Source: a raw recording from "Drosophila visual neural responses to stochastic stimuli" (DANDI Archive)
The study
The authors change ion channel expression in single cell types of the fly motion-detection circuit and image neurons during visual stimulation, to ask how input timing sets speed tuning. T4 cells (light edges) receive excitation from Mi1 and Tm3 and inhibition from Mi4 and CT1; T5 cells respond to dark edges.

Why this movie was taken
It is one of many recordings from manipulated and control flies, not chosen for what it shows, and may be uneventful. A living female Drosophila overexpresses the potassium channel slowpoke in Mi1 (label T4T5_GC6f_Mi1_Slo). Two-photon imaging (930 nm) of the optic lobe; T4 and T5 express GCaMP6f, brighter when calcium rises. Left: fluorescence, fixed contrast. Right: dF/F against each pixel's 25th percentile in this clip, from -46.0% (black) to +291.5% (white). The clip is the start of a longer recording (raw frames 1-780 of 12762), 4 averaged per frame: 195 frames, about 0.31 s apart, 0 to 59.69 s, assuming 13 Hz (a header says 3 Hz, taken as an error). Lightly smoothed, apparently already motion-corrected (black margins and jumps possible), not bleach-corrected. Stripes or uniform flicker are probably stray stimulus light. Stimulus identity and times, and scale, are not stored; no structures are labelled and orientation may be rotated or mirrored.

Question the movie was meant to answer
Does calcium in T4 and T5 neurons change during the session in this fly and, if so, where and when?

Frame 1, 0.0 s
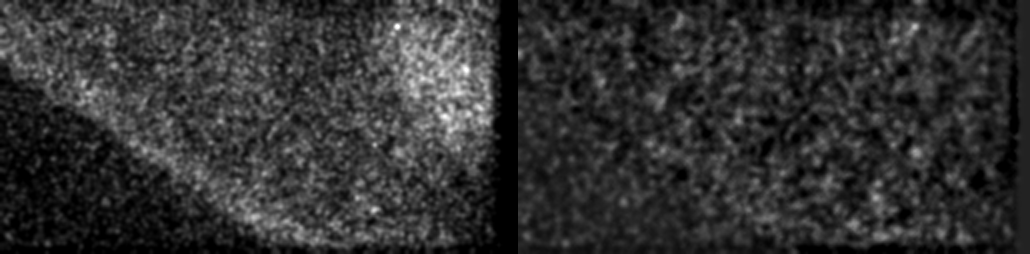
The T4 and T5 neurons in this fly's optic lobe are the first direction-selective cells of its motion pathway. In general, T4 dendrites lie in the medulla and compare neighbouring points as light edges pass, while T5 dendrites do the same for dark edges in the lobula. Both send axons to the lobula plate, where cells preferring the same direction share a layer. T4 combines excitation from Mi1 and Tm3 with offset inhibition from Mi4 and CT1, so its speed preference should depend on when those inputs arrive. Extra slowpoke, a calcium-activated potassium channel, would probably repolarise Mi1 faster and shorten its drive to T4. T5 lacks Mi1 as a main input and is a partial internal comparison.

At this moment the neurons show no organised calcium response: dF/F is fine-grained, scattered speckle with no coherent active branch, terminal or layer, as expected from photon noise over low GCaMP6f signal. The resting fluorescence shows dim tissue ending at a sharp oblique border with a slightly brighter rim, and a brighter patch deeper inside. That patch may be densely packed T4/T5 processes, or simply higher expression or better focus; its weak dF/F means brightness alone does not indicate activity. Whether a stimulus is on is unknown.

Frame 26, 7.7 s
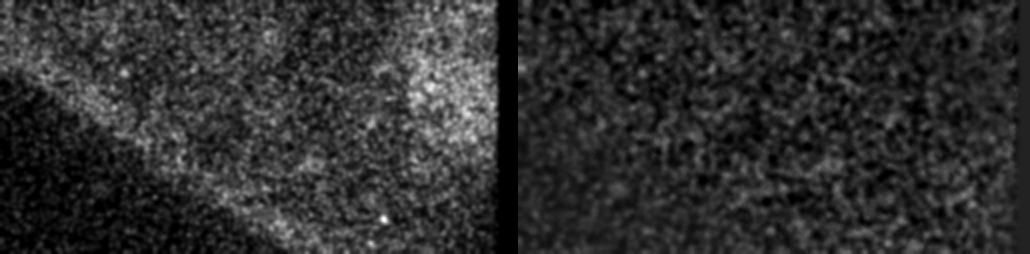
The T4 and T5 population stays near its resting calcium level over these first eight seconds. No branch, terminal field or layer brightens together, and dF/F remains fine speckle that reshuffles from frame to frame. The brightest neuropil region keeps its strong fluorescence with no matching dF/F rise, which still fits dense or strongly labelled processes better than active ones.

A few tiny puncta, one beside that region and others nearer the tissue border, reappear in the same places, so they are probably real varicosities or neurite cross-sections rather than pure photon noise. Their flicker is brief and isolated. It could reflect small local calcium transients, but the tissue has also shifted slightly, and such small structures slipping in and out of focus would look the same.

This quiet could mean no stimulus, or one that drives these cells too weakly to detect. It therefore says nothing yet about the effect of slowpoke in Mi1.

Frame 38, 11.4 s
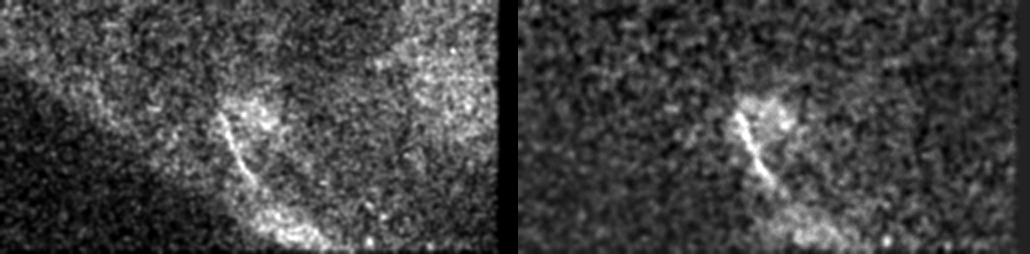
A small group of T4/T5 processes lights up, the first organised signal in this recording. It starts at 11.1 s as a patch inside the neuropil, with only a trace at the tissue border. By 11.4 s the inner activity has moved to a neighbouring tuft, and a thin neurite and a patch along the border have joined it, with dF/F near the top of the scale along the neurite.

The likeliest cause is visual drive. Stray light in the unlabelled area outside the tissue, flat before, climbs from about 8.6 s onward, so the fly's screen is probably brightening as the cells respond. A light edge crossing their receptive fields would depolarise a few columns, and calcium would enter through voltage-gated channels. In other work light edges drive T4 strongly and T5 little (PMC7069908), so these are probably T4 cells, although the labels cannot separate the two. The neurite may be an axon joining a dendritic and a terminal field.

The tissue slips slightly at 11.4 s, which may help bring the neurite into focus. Its deep neuropil does not dim once stray light is allowed for, so overall defocus is not the cause. Nothing here isolates an effect of slowpoke.

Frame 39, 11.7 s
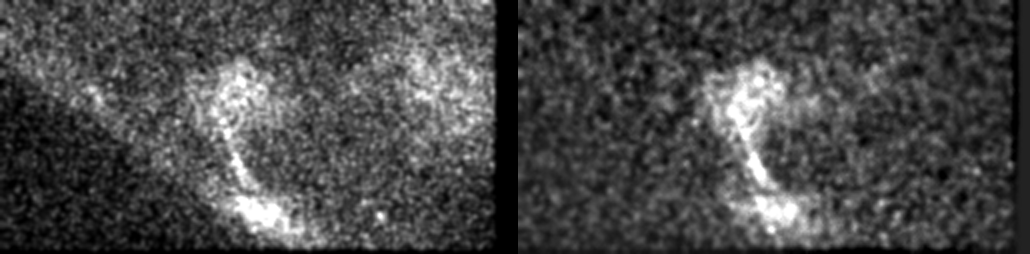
The active group of T4/T5 processes grows and moves on. The neurite stays bright, while the tuft at its inner end spreads into bright puncta and short loops, like varicosities and fine branches. The patch at the tissue border strengthens too. Most of the surrounding neuropil remains speckle, so this is not a population-wide response.

Both ends of the activity travel. The inner peak advances away from the place where it began at 11.1 s, and the border peak steps along the tissue edge, each by several times the small shift of the tissue itself. That is expected if an edge is passing from the receptive fields of one set of columns to the next, and stray light outside the tissue is still climbing. Each step also overlaps the last, so the cells first recruited are still active or still clearing calcium.

Movement contributes a little, since the neurite changes its angle and visible extent as the tissue slips. It cannot explain the travel, and the deep neuropil keeps its brightness. The bright neurite with active processes at both ends still suggests connected arbors of one or a few cells.

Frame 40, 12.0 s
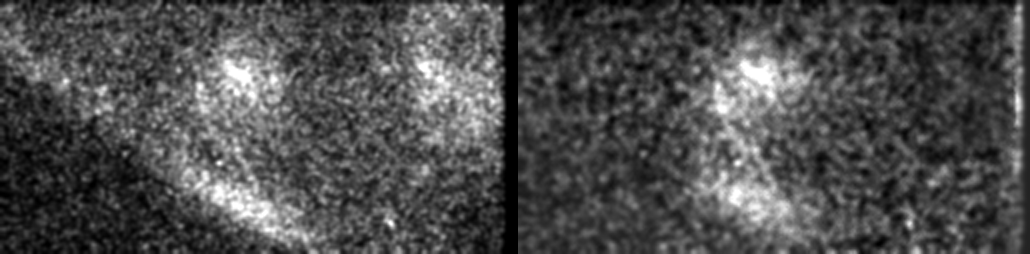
The T4/T5 response keeps travelling at both ends while the neurite joining them almost vanishes within 0.3 s. At the inner end the loops and puncta give way to one compact bright patch with a smaller one beside it, farther along the same inner path. The border patch broadens, weakens in dF/F and moves on along the tissue edge in the same direction as before.

One explanation for losing the neurite is that it belonged to cells the edge has now passed, so their calcium falls as their neighbours' rises. A small slip of the tissue, larger here than in the previous steps, may also have taken this thin process out of the focal plane, and the two cannot be separated.

The deep neuropil looks brighter, but so does the area outside the tissue, so most of that change is stray stimulus light rather than calcium or focus. With a steady deep neuropil and steps several times larger than the slip, a real calcium rise passing between neighbouring columns is the better reading of the two patches.

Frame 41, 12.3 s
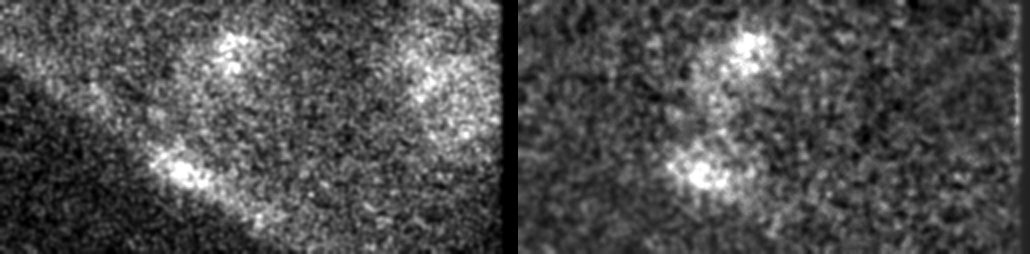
The T4/T5 response takes another clear step. In 0.3 s the border patch becomes more compact and brighter in dF/F and relocates along the border, while its previous site fades towards baseline. The inner patch moves too, by rather more than half as far. The tissue itself barely moves, so a slide of the whole tissue cannot explain either step.

This favours a calcium rise that passes from one group of processes to the next. T4 and T5 are arranged retinotopically, one set per visual column, so a moving edge would activate neighbouring columns in turn, in both dendritic and terminal neuropil. Two separate spots shifting together fit that. The stimulus is not recorded, but stray light outside the tissue is about halfway through its climb, as it would be with a light edge part-way across the screen.

The bright neurite seen just before fits the same picture: connected arbors of a few cells can be lit briefly as the edge crosses their columns, before the next cells take over.

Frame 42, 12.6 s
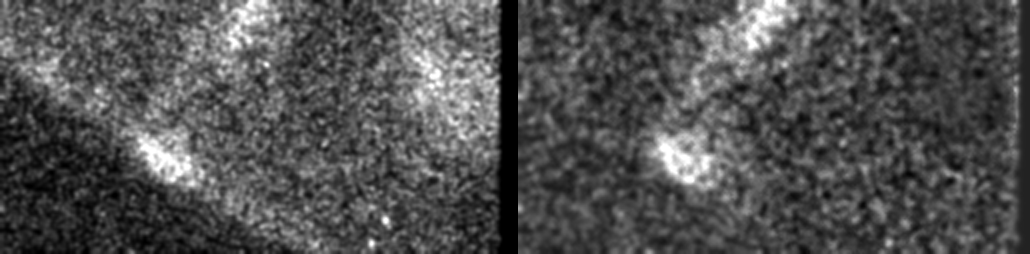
The T4/T5 response travels on. Active processes at the border take another step along the tissue edge, partly overlapping their last site while its trailing side falls back towards baseline. The inner patch advances too, stretching deeper until it leaves the imaged field, and a faint diffuse band now trails from it towards the border patch.

The two patches move apart while the tissue hardly shifts, so a rigid slide cannot explain both. Since 11.4 s the border activity has moved along the edge at a nearly constant rate, and so has the inner activity along its own path. A steady speed in two places is what one edge sweeping two retinotopic maps would produce. The band is probably connecting axons, or intermediate branches, of active cells. Assigning these patches to particular neuropils would still be a guess.

Stray light outside the tissue is nearing the end of its climb, so the sweep is probably almost complete. The association points to a light edge and therefore to T4, but only indirectly, and it does not test slowpoke in Mi1.

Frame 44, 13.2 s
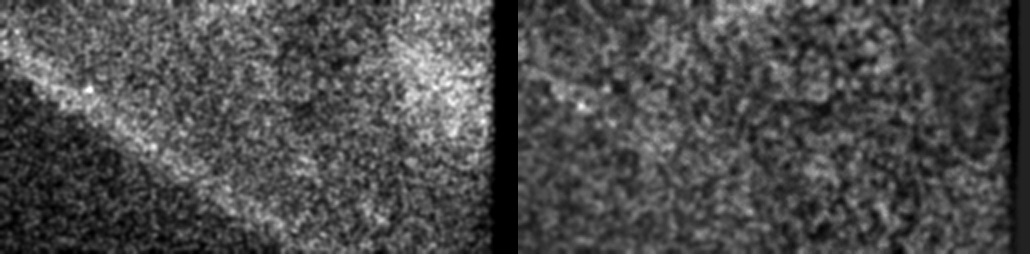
The T4/T5 response collapses. The border patch and the inner patch both weaken within 0.3 s and are almost gone by 0.6 s, leaving a faint haze where the border patch was and a trace at the edge of the field where the inner one was leaving. The band between them also sinks into speckle. These losses fit the end of drive to connected processes: calcium is pumped out, and GCaMP6f is fast enough to show much of the fall.

The border response has not simply stopped in place. As the patch fades, a weaker rise appears at the far end of the same tissue edge, on the side towards which the activity was travelling. The tissue slips sideways at 13.2 s, but the rise is already present at 12.9 s, before that slip. Columns farther along the edge are therefore probably recruited late and weakly.

Stray light levels off at the same time, so the edge has probably finished crossing the screen. The deep neuropil is brighter than before the episode largely because of that light. It does not suggest that bright, inactive processes merely passed through focus.

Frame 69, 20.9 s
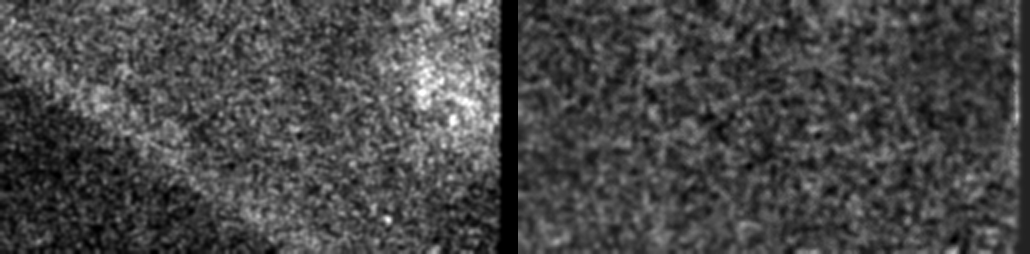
The T4/T5 population returns to resting calcium and stays there for almost eight seconds. A last small patch shows far along the border at about 13.5 s, the remaining haze there is gone by about 14.5 s, and no arbor, terminal field or column-like patch lights up afterwards. The episode was therefore isolated and a little over two seconds long, with no lasting calcium rise and no repeat so far.

Stray light outside the tissue stays at its new, higher level throughout, more than twice that before the episode. The slightly raised dF/F everywhere, including outside the tissue, is that light and not calcium. If the screen is now steadily bright, these cells do not answer brightness itself: they were active only while it was changing, as expected of cells that detect moving edges.

The deep neuropil keeps its strong fluorescence with little local dF/F, and a punctum near the border reappears without a strong rise, so it is probably a resting varicosity. Small tissue shifts continue without producing such patches, so movement alone probably did not cause the episode. Silence under steady light cannot show what slowpoke does in Mi1.

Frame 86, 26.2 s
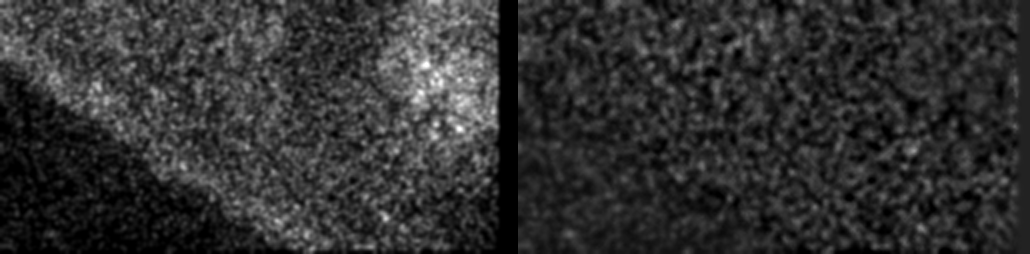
A second, weaker response crosses the T4/T5 processes, this time as the light falls. Stray light outside the tissue drops from about 21.2 to 25.5 s, and within that drop a faint patch appears in the inner neuropil at 22.5 s. By 23.4 s a compact, branched process has strong dF/F, and by 24.3 s a broader patch lies farther along. The last trace leaves the imaged field by about 25.5 s. The path and direction are those of the first response's inner patch.

The successive sites, each dark again as the next lights up, fit retinotopic neighbours driven by a dark edge crossing the screen in the same direction as the earlier light edge. Dark edges drive T5 and leave T4 almost silent in other work (PMC7069908), so this is probably mainly T5 activity.

The tissue border fits that division. It was strongly active with rising light but now carries only a weak wave, less than a third as strong. A separate small patch flickers at the field limit near the opposite end of the tissue edge. The border may therefore be mainly T4 dendrites, and the inner neuropil a place where terminals of both types lie. The deep neuropil stays in place. No slowpoke effect can be inferred.

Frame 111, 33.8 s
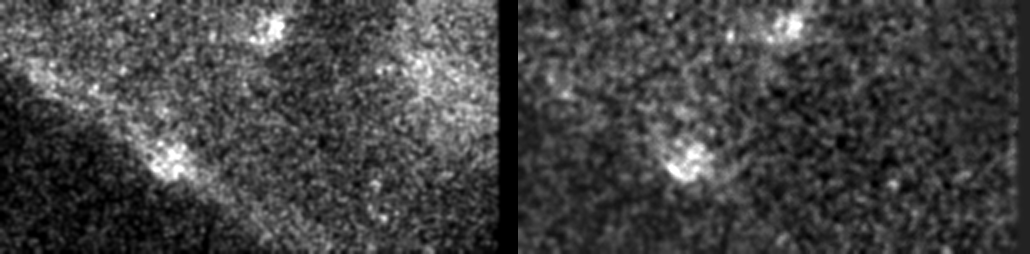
The T4/T5 population rests, then responds a third time, again as the light rises. Stray light outside the tissue is low and steady from about 26.5 s and starts to climb at 32.3 s. At 32.9 s a compact patch lights up at one end of the tissue border, the end where the first response finished. It creeps along the edge until 33.5 s. By 33.8 s activity has jumped to a patch farther along the border and to another inside the neuropil, near the field limit where the first response left.

The border activity is already travelling, and in the opposite direction to the first episode. That is what a light edge sweeping back the other way would do. The gap it skips may hold few labelled cells in this plane.

Paired patches would fit dendrites and axon terminals of the same few columns being driven together. Strong border activity with rising light, but little with falling light, again suggests T4 dendrites there. The deep neuropil does not dim, so a focus shift is an unlikely cause. Responses tied to each change in stray light point to a repeating stimulus, although its identity is not stored. Nothing here isolates slowpoke in Mi1.

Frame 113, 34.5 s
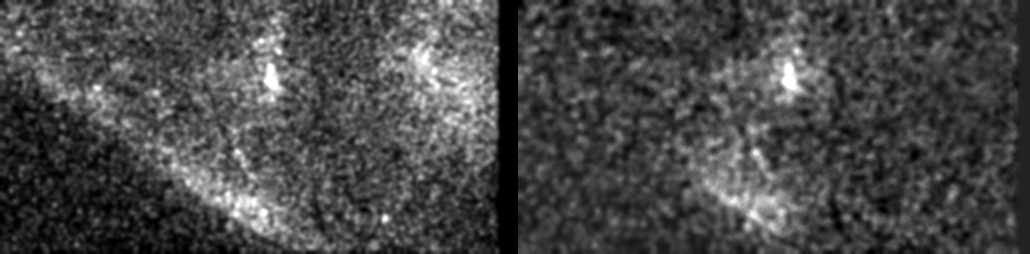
The third response travels: calcium passes from one set of T4/T5 processes to the next at two places at once. The border activity advances along the tissue edge, becoming broader and weaker, while its 33.8 s site falls back towards baseline. The inner activity strengthens into a compact patch, then moves farther into the imaged field as a narrow bright process with faint branches trailing behind. Both take a short step, then a longer one, which suggests a shared drive.

Both patches run along the same tracks as in the first episode, but backwards. There they moved apart and the inner one left the field; here the inner one has come in from that limit and the two draw closer. Opposite sweep directions over one retinotopic map explain this directly. In T4, opposite directions are carried by different subtypes with terminals in different lobula plate layers (PMC6338461), so the cells active here are probably not those of the first episode.

Stray light is still climbing, as with a light edge part-way across the screen. The tissue moves far less than the patches, so movement is an unlikely cause. A thin neurite now also appears between the patches, perhaps a connecting axon.

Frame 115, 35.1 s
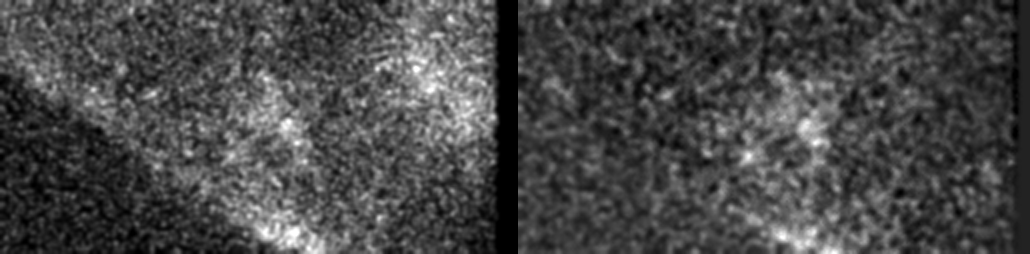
The third response keeps travelling, then weakens at its inner end. At 34.8 s the inner T4/T5 processes form a longer, still strong patch reaching toward the border. By 35.1 s that site has fallen to a faint haze, and dimmer puncta stand just ahead of it. The border activity meanwhile steps along the tissue edge in the same direction as before, reaching the limit of the imaged field.

Recruitment at the leading side with recovery behind again fits a moving edge driving successive columns. The dimmer inner site probably means less calcium entry there, or cells lying partly outside the focal plane. The deep neuropil keeps its place and brightness, so general defocus is unlikely, although a small jump at the frame margin means the abrupt inner drop may be partly movement.

The thin neurite is reduced to a punctum near its former upper end, perhaps a varicosity. I can no longer trace it between the patches, so its role as a connecting axon remains unproven.

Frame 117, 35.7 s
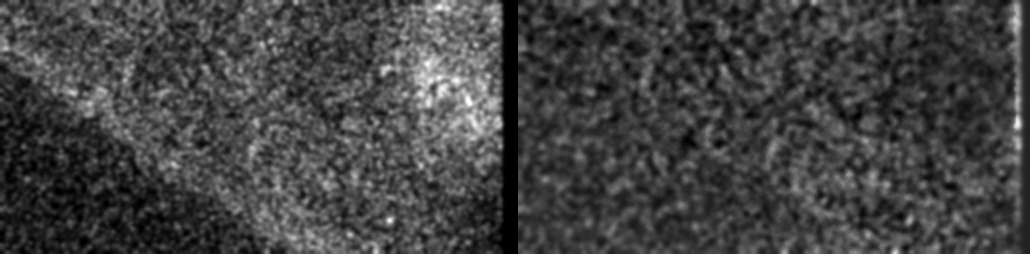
The third T4/T5 response ends. By 35.4 s the inner puncta have fallen to a faint, diffuse haze and the border patch almost disappears. By 35.7 s only slightly raised speckle remains, a little farther along the tissue. The border activity had already reached the limit of the imaged field, so there the wave may have moved on out of view. The inner haze fades at the far end of its path, close to where the first response began.

Both signals therefore end where their visible columns end. The cells lose drive because the edge has moved beyond their receptive fields, and calcium is then pumped out at a speed GCaMP6f can largely follow. Stray light has not yet reached its plateau, which fits an edge still crossing parts of the screen seen by other columns.

Counting the early border patch, the episode lasted a little under three seconds, slightly longer than the main part of the first. The deep neuropil stays bright, so overall defocus does not explain the loss, although the tissue edge shifts and may exaggerate its abruptness. This decay says nothing about slowpoke in Mi1.

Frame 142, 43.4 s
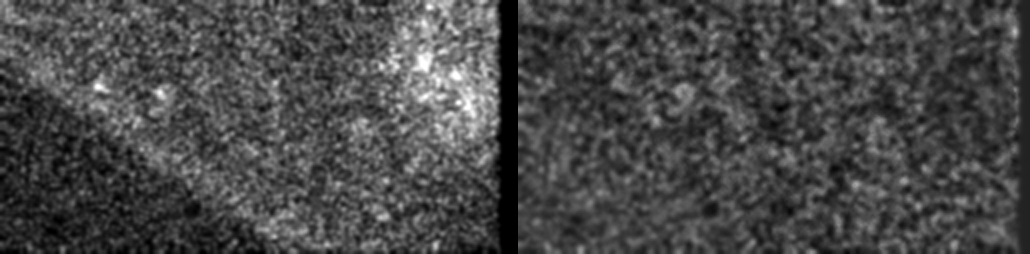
The T4/T5 population returns to resting calcium and stays there for nearly eight seconds. The last haze of the third episode is gone by 36.9 s, and no process group, paired patch or travelling signal rises above speckle in the sampled frames. These are about 1.3 s apart, so a two-second response like the earlier ones should have been caught, but a very brief one could have been missed.

Two puncta, one at the tissue border and one slightly inside it, reappear at about the same places and stand out at 43.4 s, when only the inner one has a weak dF/F rise. They are probably varicosities or neurite cross-sections returning to focus as the tissue shifts. A small calcium transient in the inner one is possible, but one frame cannot show this.

The silence fits cells that respond only when driven. If the roughly 11 s rhythm is real, another response should follow within a few seconds; its absence would weaken the repeating-stimulus reading.

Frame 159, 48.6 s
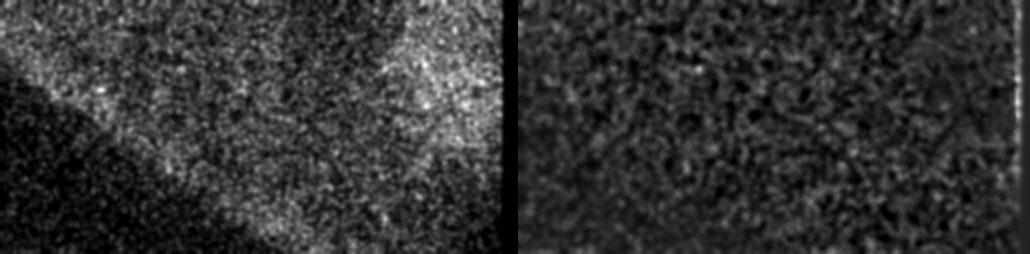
The T4/T5 population responds a fourth time, the weakest episode so far and again during falling light. Stray light outside the tissue drops between about 44.3 and 48.6 s. At 45.8 s a faint rise appears in the inner neuropil at the limit of the field. It then moves steadily inward, becoming a compact, stronger dF/F peak at 46.8 s, and is a dim haze at the far end of the path by 47.4 s. Its direction is that of the third response and opposite to the second.

The four responses so far therefore form a sequence: light edge and dark edge one way, then light edge and dark edge back. Successive columns driven by a moving edge explain this far better than tissue sliding, since the tissue hardly moves.

The tissue border, strongly active in both light-edge responses, shows no ordered wave here. Instead a small patch lights up at 46.8 to 47.4 s at the field limit near the upper end of that border, where a similar one flickered in the second response. This fits T4 dendrites along the border, T5 dendrites in a separate layer just entering the field, and terminals of both types in the inner neuropil. The identities remain inferred, and no slowpoke effect can be read from them.

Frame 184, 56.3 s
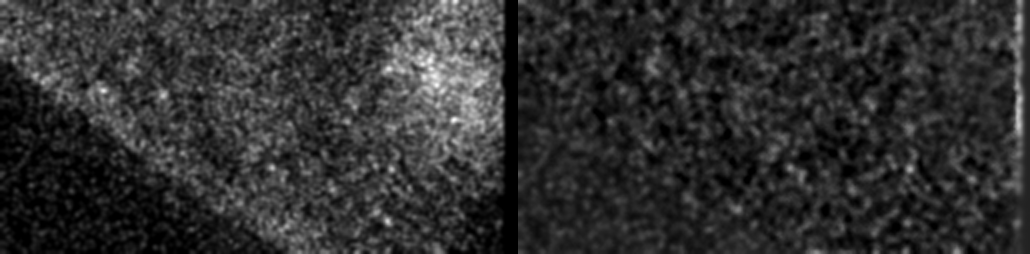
The T4/T5 population rests again for nearly eight seconds after its fourth response. No process group, paired patch or travelling signal rises above speckle, so calcium stays near baseline and the last response leaves no detectable after-effect. The deep neuropil remains bright with little dF/F.

The exception is the small punctum just inside the tissue border, which stands out at 51.1 s with a modest dF/F rise and is back near baseline by 52.3 s. It also rose weakly at 43.4 s and is visible again at 56.3 s, so it is probably a real varicosity. A local calcium transient is possible, but slight movement through focus would look the same.

Stray light outside the tissue is low and steady from about 49.5 s. The cells have therefore been silent under both steady bright and steady dim light, and active only during changes between them. Light has begun to change about every 12 s, so the next change should start at about 56 to 57 s, with a response one to three seconds later. Rest between responses cannot reveal a slowpoke effect.

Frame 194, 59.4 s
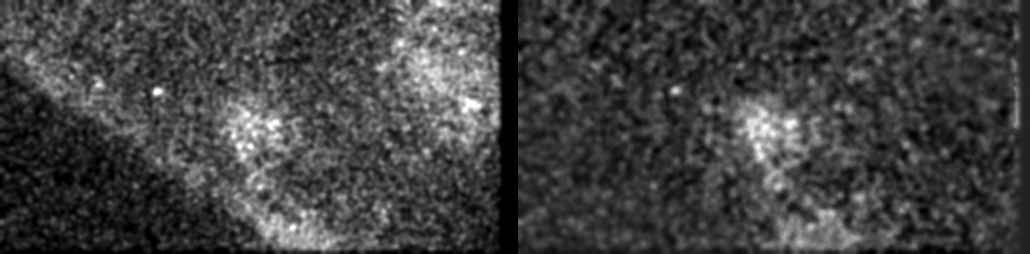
The T4/T5 population responds a fifth time as stray light rises again from about 57 s. The first sign is a patch at one end of the tissue border, faint from 58.2 s, clear at 58.8 s and almost gone at 59.1 s. At 59.1 s a separate compact patch appears in the inner neuropil. By 59.4 s the inner activity has moved on into a stronger, branched patch and a weaker one has appeared at the opposite end of the border.

The two border patches cannot be one wave travelling between them. The later pair, however, repeats the first episode closely: the 59.1 s patch lies where that response began at 11.1 s, and the 59.4 s pattern resembles that at 11.4 s. A stimulus cycle of 48 s, made of light and dark edges in each of two directions, would explain this and the reversed third and fourth responses. The early border patch had no clear counterpart at 10.8 s, so some columns respond less reliably.

A beaded, looped process now runs between the two later patches, so they may belong to connected T4 cells, although overlapping neurites would look similar. The tissue moves only slightly. The clip ends before recovery can be judged, and slowpoke's effect stays unknown.

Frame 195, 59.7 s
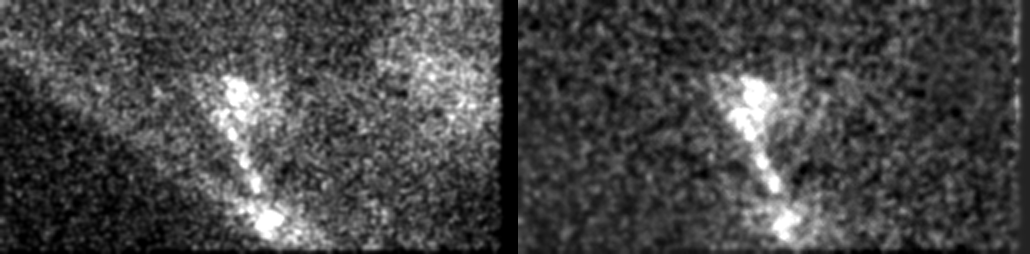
The fifth T4/T5 response is still building as the clip ends. Within 0.3 s the inner processes develop from a diffuse patch into a branched tuft with dF/F near the top of the scale, and the border activity becomes compact and much stronger. Between them, a chain of bright beads now forms an almost continuous neurite. The beads are probably varicosities of an axon linking two arbors of one or a few strongly driven cells, with calcium raised along its length.

This pattern closely reproduces that at 11.7 s, 48 s earlier, down to the tuft, the neurite and the border patch. Both patches are also stepping in the same directions as they did then. The same columns, and probably some of the same cells, are being driven by the same light edge. If they are T4 cells, the neurite would be an axon carrying the signal from dendrites in the medulla to terminals in the lobula plate, the route these cells take in general (PMC7069908).

The punctum near the border disappears, so a slight focus change is possible, but the tissue hardly shifts and the deep neuropil keeps close to its resting brightness. Peak and recovery lie beyond the clip, and slowpoke's effect remains untested.

